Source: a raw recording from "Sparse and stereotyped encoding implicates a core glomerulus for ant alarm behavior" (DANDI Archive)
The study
The authors image odour-evoked calcium signals in the antennal lobe, the brain's first smell centre, of living clonal raider ants (Ooceraea biroi). They give alarm pheromones, general odorants or paraffin oil (negative control) to ask how alarm pheromones are represented across glomeruli and how alike this is between individuals.

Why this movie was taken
It is one recording of many, from the unilateral alarm pheromone set; other recordings of this ant include a second with the same odour and one with another pheromone. A transgenic worker, 98-104 days into adulthood, expresses GCaMP6s in olfactory sensory neurons, whose axons end in the glomeruli; brightness rises with calcium. The alarm pheromone 4-methyl-3-hexanol (12%) is given from 2.3 to 7.3 s. Right antennal lobe; up is lateral, right is anterior (the picture may be rotated or mirrored). Left: fluorescence, dim planes brightened. Right: largest dF/F among planes relative to the first two volumes, black 0% or less, white +225%; falls are not shown. 40 volumes, about 1.2 s apart, 0 to 47.18 s; 0.385 µm per pixel. Maximum projection of 8 of 33 planes (35-140 µm deep, 15 µm apart), so depths overlap and some are skipped. Sideways movement was corrected per plane; depth drift or remaining movement can cause speckle, patches or bright edges on the right. Nobody chose it for what it shows.

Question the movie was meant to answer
Does fluorescence in the antennal lobe change around the odour period, and if so where, when and for how long?

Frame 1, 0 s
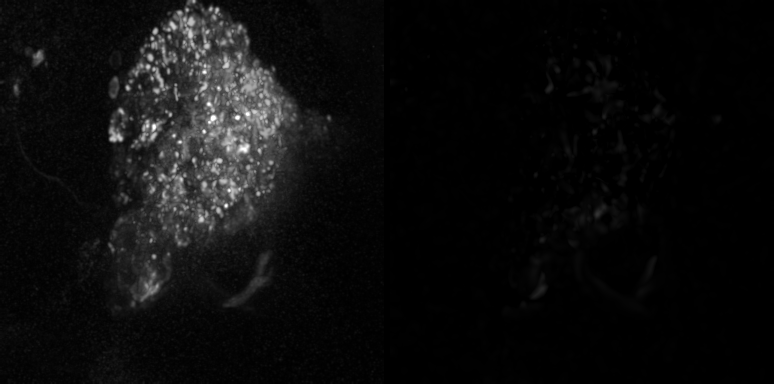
Olfactory sensory neurons in this ant's antenna send their axons into the antennal lobe, where the axons end in glomeruli. In insects generally, neurons with the same odorant receptor tend to converge on the same glomerulus, and clonal raider ants have about 500 of them. When an odorant binds, the neuron depolarises and fires, and calcium enters its terminals through voltage-gated channels, driving transmitter release onto projection neurons and local interneurons. Because GCaMP6s is in the sensory neurons, this movie reports the lobe's input rather than its output. The experiment asks which terminals 4-methyl-3-hexanol recruits, and for how long.

The lobe is now at rest, about 2 s before odour. Resting GCaMP6s already outlines densely packed axon endings, with many bright puncta that are probably swollen terminals or indicator-rich spots; brightness alone does not show activity. A dimmer rounded lobule lies at the posterior-medial end, and a curved strand on the medial side may be an axon bundle or an autofluorescent trachea. The dF/F map is nearly black. Its faint scattered streaks follow no clear glomerular outline, and since this volume is part of the baseline, they probably reflect noise, slight movement or small spontaneous fluctuations rather than an odour response.

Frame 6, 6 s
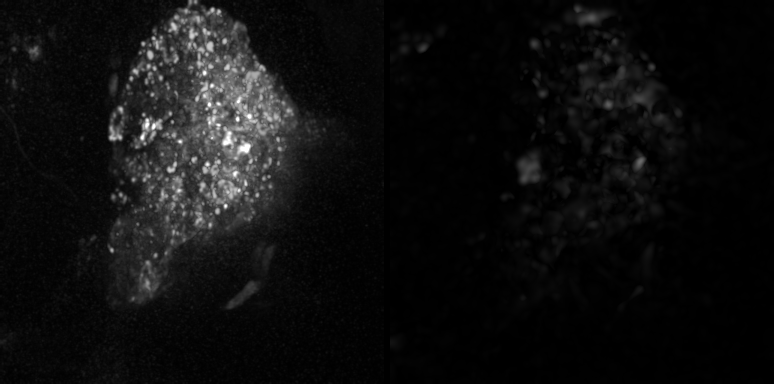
Olfactory sensory neuron terminals in one compact region at the lobe's posterior edge, about midway between lateral and medial, seem to be taking up calcium, but this is probably not a response to 4-methyl-3-hexanol. GCaMP6s there is faintly raised at 4 s, clear by 5 s and still up at 6 s. The patch is rounded and about glomerulus-sized, as expected if axons sharing a receptor fire together, and the surrounding terminals keep nearly the same brightness, so movement alone explains it poorly. Its timing does not fit the odour well. In a second recording of this ant with the same odour, and in two other ants, the clear responses begin only at 7 to 8 s, and a related study with a similar set-up reports a 3 s odour delay (PMC11265976). This region did not light up in that second recording, and in a recording with another pheromone it brightened at about 23 s. Spontaneous firing is therefore a better guess.

A smaller anterior spot is less convincing. It was already bright in the volume at odour onset, when the lateral haze and the medial strand also changed, and it sits beside very bright terminals, so slight depth movement could explain it. Weak speckle across the lobe, and brightening outside it, also suggest movement. No input can yet be tied to the odour.

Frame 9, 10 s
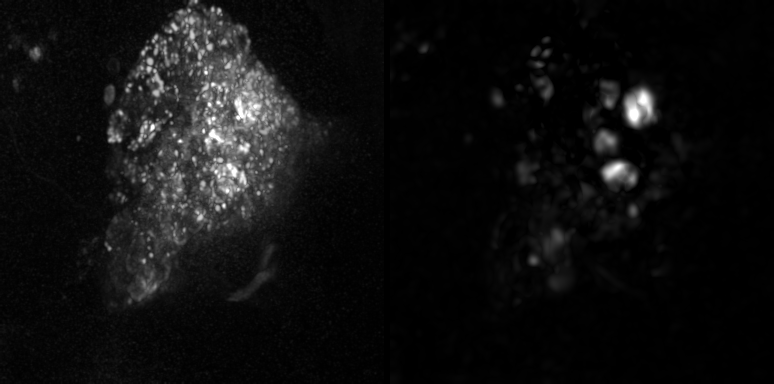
Sensory neuron terminals in a few glomeruli of the anterior half of the lobe are now taking up calcium strongly. Two rounded patches, one near the anterior edge and about 14 µm across, the other more medial and about 11 µm, emerge at 7 s, rise steeply by 8 s and are still bright or brighter at 10 s; the raw GCaMP6s signal brightens there too. At 10 s the medial one averages roughly +110%, while parts of the anterior one reach the map's +225% ceiling. Two weaker patches lie between or beside them, with fainter ones toward the posterior-medial lobule. Most terminals stay near baseline, so the input remains sparse, as expected if few receptor types bind 4-methyl-3-hexanol well; related alarm pheromones also activate only a few of the roughly 500 glomeruli in this species (PMC11265976).

The rise begins late in the pulse and outlasts its nominal end at 7.3 s. The same pair begins at 7 s in this ant's second recording with this odour, so a fixed delivery delay probably explains most of the lag; lingering odour and slow GCaMP6s kinetics could prolong the signal. A dark curved line divides the strongest patch from 8 s, which may mean clustered terminals, overlapping depths or two neighbouring glomeruli.

The posterior patch is already fading as the strong pair rises, so it follows a different time course and its firing was probably not driven by this odour. The small anterior spot has gone, which favours movement there.

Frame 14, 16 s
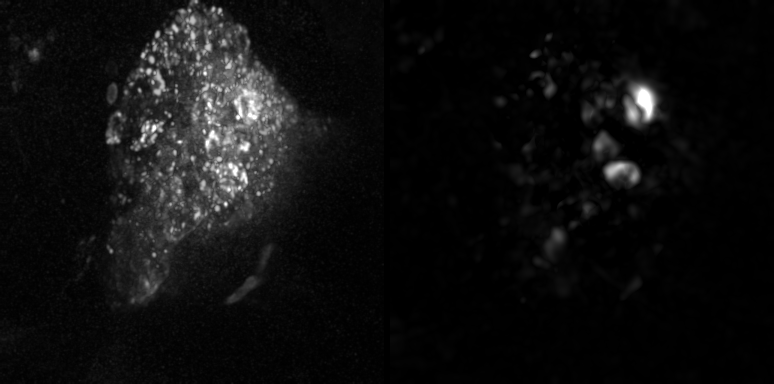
Sensory neuron terminals in the two strongest glomeruli are still holding high calcium at 16 s, almost 9 s after the nominal odour end. The medial one stays close to its peak until 15 s, then slips by about a fifth at 16 s. Indicator decay alone, usually seconds or less for GCaMP6s, would probably have dimmed them more, so the axons may still be firing or clearing calcium slowly; lingering odour or slow receptor deactivation at this high dose could each sustain that.

The anterior patch is becoming more uneven across the dark curved line already present at 8 s: its anterior-lateral part stays at or near the map's ceiling, where a small loss would not show, while its posterior-medial part falls steadily to about two thirds of its 10 s level. These could be two neighbouring glomeruli with different decay, or one glomerulus sampled unevenly in depth. In this ant's second recording with the odour the posterior-medial part did not fade ahead in this way, so movement probably contributes here.

Weaker inputs differ: the patch posterior to the anterior glomerulus fades after 11 s, while the one between the strong pair and a faint one toward the posterior-medial lobule persist. The medial strand and lateral beads flicker from volume to volume, which favours movement there.

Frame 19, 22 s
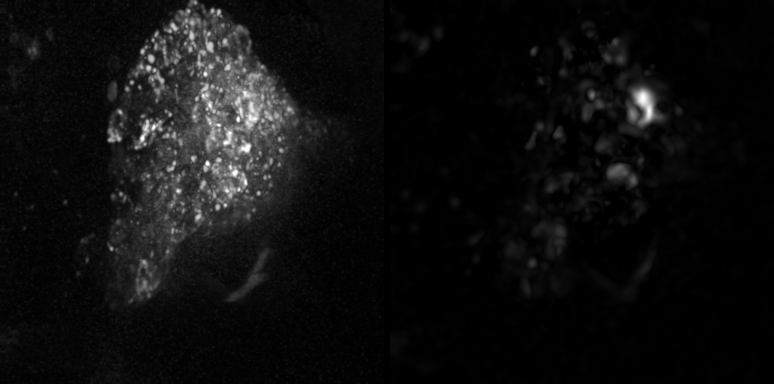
Sensory neuron terminals in the two strongest glomeruli are slowly losing calcium, though both remain above baseline almost 15 s after the nominal odour end. The medial glomerulus declines most clearly: its dF/F stays level from 16 to 18 s, then sags to about half that by 22 s, and the weaker patch between the pair fades with it. Firing in these axons is probably waning as lingering odour clears or receptors deactivate, while pumps remove the calcium.

The anterior-lateral part of the anterior glomerulus drops abruptly at 18 s and recovers at 19 s, while its posterior-medial part first holds and then fades, leaving a bright crescent. A dip and recovery within one or two volumes is quick for calcium read through GCaMP6s, so slight depth movement may be involved. However, neighbouring terminals keep much the same texture, and the medial strand has been changing shape all along, so the cause of the dip remains open. The new speckle across the lobe and lobule is weak evidence for newly recruited inputs, and movement may exaggerate the decay.

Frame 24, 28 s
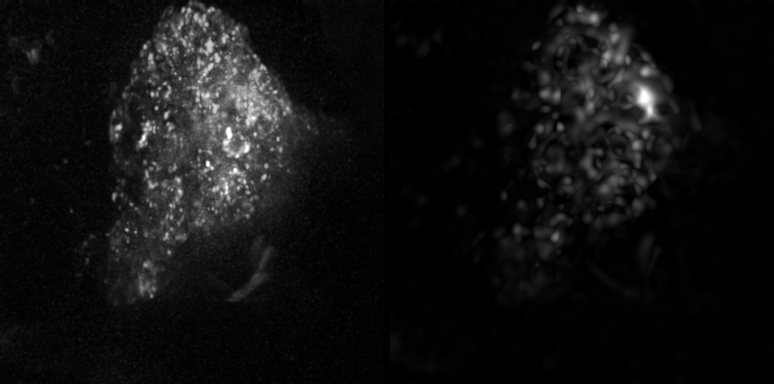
Sensory neuron terminals in the anterior glomerulus still seem to hold raised calcium about 21 s after the nominal odour end, while the medial glomerulus is nearing baseline. The anterior dF/F signal keeps its place and comma shape from 23 to 28 s, although its posterior-medial part is lost at 23 s. Lingering odour or slow receptor deactivation could keep these axons active, but a lasting depth offset beside bright terminals could also hold up part of this signal, so its level is not a clean measure of calcium.

The medial glomerulus loses its compact outline and by 28 s barely stands out from its surroundings, consistent with waning input and calcium clearance, though drift may hasten the apparent loss.

The lobe-wide mottling probably does not mean that many new receptor types have been recruited. It jumps at 23 s, eases by 25 s and is strongest at 28 s, as rings and streaks rather than whole glomeruli, while the raw puncta rearrange and the medial strand changes shape. The small spot beside the medial glomerulus at 23–27 s is equally doubtful.

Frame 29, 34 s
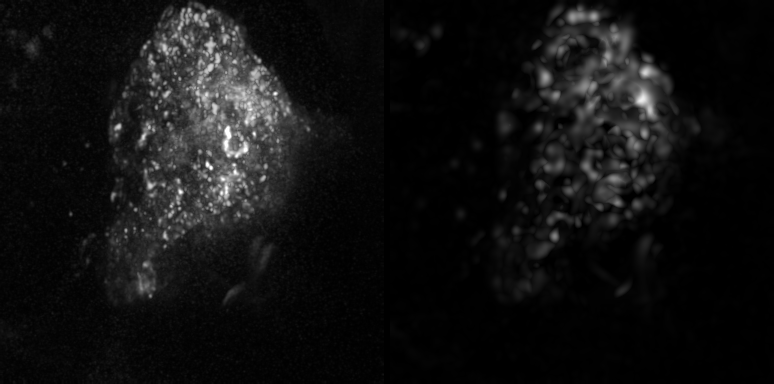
Sensory neuron terminals in the anterior glomerulus are probably still losing calcium, about 27 s after the nominal odour end. Its dF/F core dims and shrinks gradually from 28 to 31 s, then changes little to 34 s, staying the brightest spot in the lobe. A slow decline in one place suits waning receptor drive with calcium being pumped out, but the plateau could be residual firing or a lasting depth offset.

The medial glomerulus shows no clear further decline. A weak patch remains near its site, cut by streaks, too close to the mottling to call activity.

The mottling keeps much the same rings and streaks from volume to volume, as expected if the tissue now sits displaced from its baseline position. A band posterior to the anterior glomerulus flares at 33 s and largely fades by 34 s, while the medial strand keeps changing shape. The spot brightening anterior-lateral to the core is therefore probably movement too, rather than a newly recruited input.

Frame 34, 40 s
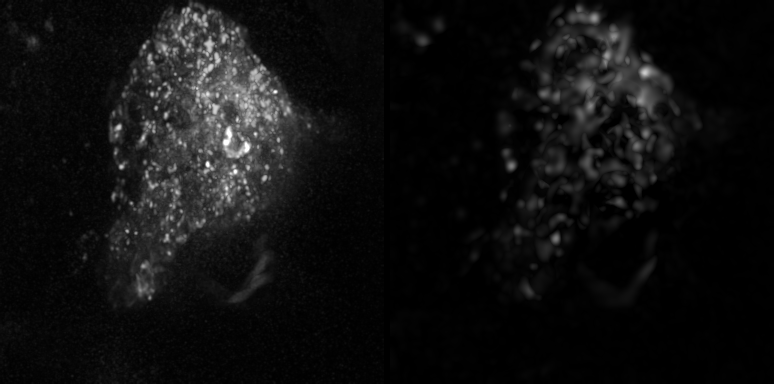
Sensory neuron terminals in the anterior glomerulus show no clear further calcium loss until 38 s, almost 31 s after the nominal odour end, and then their dF/F core drops within one volume at 39 s, leaving a dim, diffuse patch at 40 s. Calcium clearance alone should continue the earlier slow decline. The lobe probably shifted in depth instead: at 39 s the bright ring of terminals medial to this glomerulus breaks into separate blobs, then re-forms as an arc, and dark rounded gaps open among the posterior terminals. The plateau therefore cannot be read as steady firing, nor the drop as the moment input stopped.

The anterior-lateral spot stays put and now outshines the core, but its late appearance amid movement still makes it a poor candidate for odour input. The weak patch at the medial glomerulus breaks up by 40 s, leaving no convincing residual response. Beads brightening along the posterior edge from 36 s are probably movement too.

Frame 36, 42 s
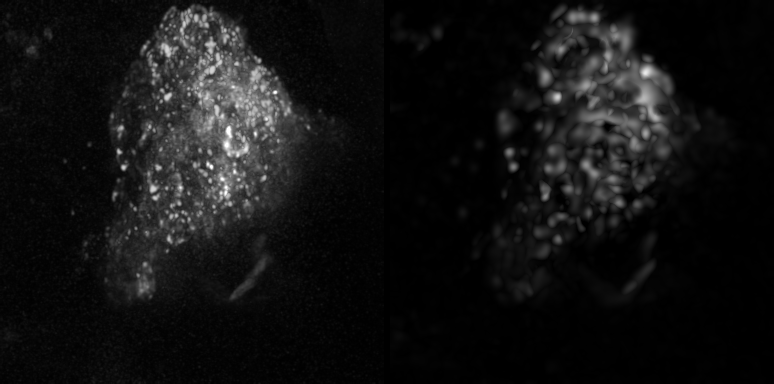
The lobe has probably shifted in depth again, so most of the dF/F increase at 41 and 42 s is unlikely to be new sensory input. It appears as beads, rings and streaks spread over much of the lobe almost 35 s after the nominal odour end. Meanwhile the bright ring of terminals medial to the anterior glomerulus regains the shape it had before 39 s at 41 s, then dims at 42 s while staying in one piece. The band posterior to this glomerulus, which flared briefly at 33 s, also returns at 42 s, as expected if the tissue revisits a similar position, perhaps through muscle or haemolymph pumping.

The diffuse patch at the anterior glomerulus brightens again over both volumes, without new odour and in step with the lobe-wide mottling. This supports reading its 39 s drop as movement, and its axons may still hold some calcium, though renewed spontaneous firing or displaced bright terminals could look the same. The medial glomerulus regains no compact outline, so I still see no convincing residual response there.

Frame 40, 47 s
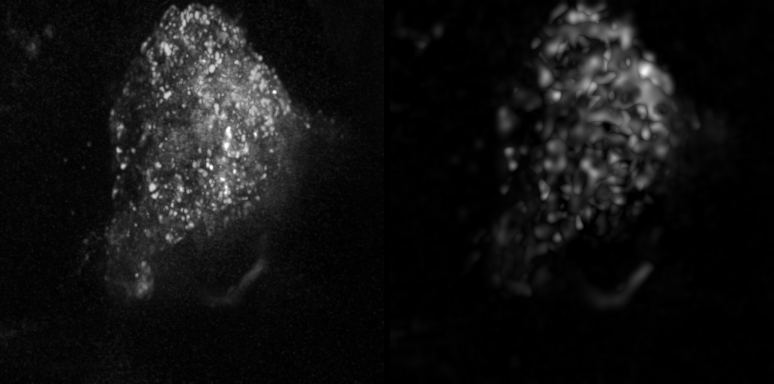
The lobe appears to be rocking between a few depths, with no convincing new sensory input up to 47 s, almost 40 s after the nominal odour end. The ring of terminals medial to the anterior glomerulus is visible at 42 and 45 s but broken at 44 and 46 s, and the band posterior to that glomerulus strengthens and fades almost in step, partly returning at 47 s. The medial strand also changes shape repeatedly. Muscle or haemolymph pumping, sampled slowly, could cause this.

The diffuse anterior patch and the anterior-lateral spot barely change. Without further decay, they look more like displaced bright terminals than calcium being cleared, although weak residual firing remains possible. The medial glomerulus does not re-form.

Overall, the best-supported response is sparse: terminals in a few glomeruli take up calcium from about 7 s, and the strongest medial one nears baseline by about 28 s. Movement hides when the anterior input ended.

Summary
Olfactory sensory neurons bring odour information into the antennal lobe. Their terminals take up calcium when they fire, so GCaMP6s here reports the lobe's input. At rest (0 s) the terminals are brightly outlined but dF/F is nearly black. Terminals in a small posterior patch brighten from 4 to 6 s and fade as the main response rises; this is probably spontaneous activity rather than an odour response. From 7 s, terminals in an anterior and a more medial glomerulus load strongly, with a few weaker neighbours, while most of the lobe stays near baseline. This sparse pattern suggests that few receptor types respond well to 4-methyl-3-hexanol, as for related alarm pheromones in this species (PMC11265976). Both strong glomeruli remain raised at 16 s. The medial one holds to about 15 s, falls to less than half its peak by 22 s and nears baseline by 28 s, probably as receptor drive wanes and calcium is cleared. The anterior signal lasts longer, but especially from 23 s the lobe probably shifts in depth. Rings and streaks then spread across it, and no convincing new input appears by 47 s.

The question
Yes for where and when, only partly for how long. Fluorescence rises around the odour period in a few glomerulus-sized regions, mainly in the anterior half of the lobe. The rise appears at 7 s, about 5 s after nominal odour onset, is steep by 8 s and strong at 10 s, when raw GCaMP6s also brightens. It outlasts the pulse: both strong glomeruli are raised at 16 s, and the medial one nears baseline by 28 s. The same pair rises at 7 s in this ant's second recording with this odour. It does not in its recording with 0.75% 6-methyl-5-hepten-2-one, so airflow alone is an unlikely cause, though no paraffin oil recording was compared. That heptenone recording does show much the same rings and streaks, already at 4 s, which supports reading the late mottling here as movement. When the anterior response ended is unclear. Skipped depths could hide other responding glomeruli.

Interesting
1. Sensory terminals hold calcium for many seconds after the pulse: the medial glomerulus takes about 11 s to fall from its peak to half, and this ant's second recording is similarly slow. This could be lasting receptor activation, slow calcium clearance or lingering odour. I am confident it persists to 16 s, but not of the cause. Measuring odour at the antenna with a photoionisation detector, recording from sensilla and lowering the dose would separate these.

2. A posterior glomerulus-sized patch seems to be active on its own schedule. It brightens here before the other responses, barely changes with the odour in this ant's second recording, and brightens at about 23 s in the heptenone recording. Its neurons may fire spontaneously, although movement could contribute. Confidence is low to moderate. Long recordings without odour, with a calcium-insensitive reference fluorophore, would test it.

3. The anterior glomerulus is divided by a dark line from 8 s, and its posterior-medial part fades first by 16 s. It could contain subcompartments, or be two neighbouring glomeruli with different receptors. Confidence is low, because the uneven fading did not recur in the second recording and the brightest part is at the map's ceiling. Denser depth sampling, followed by antibody staining of glomerular boundaries in the same brain, would help decide.

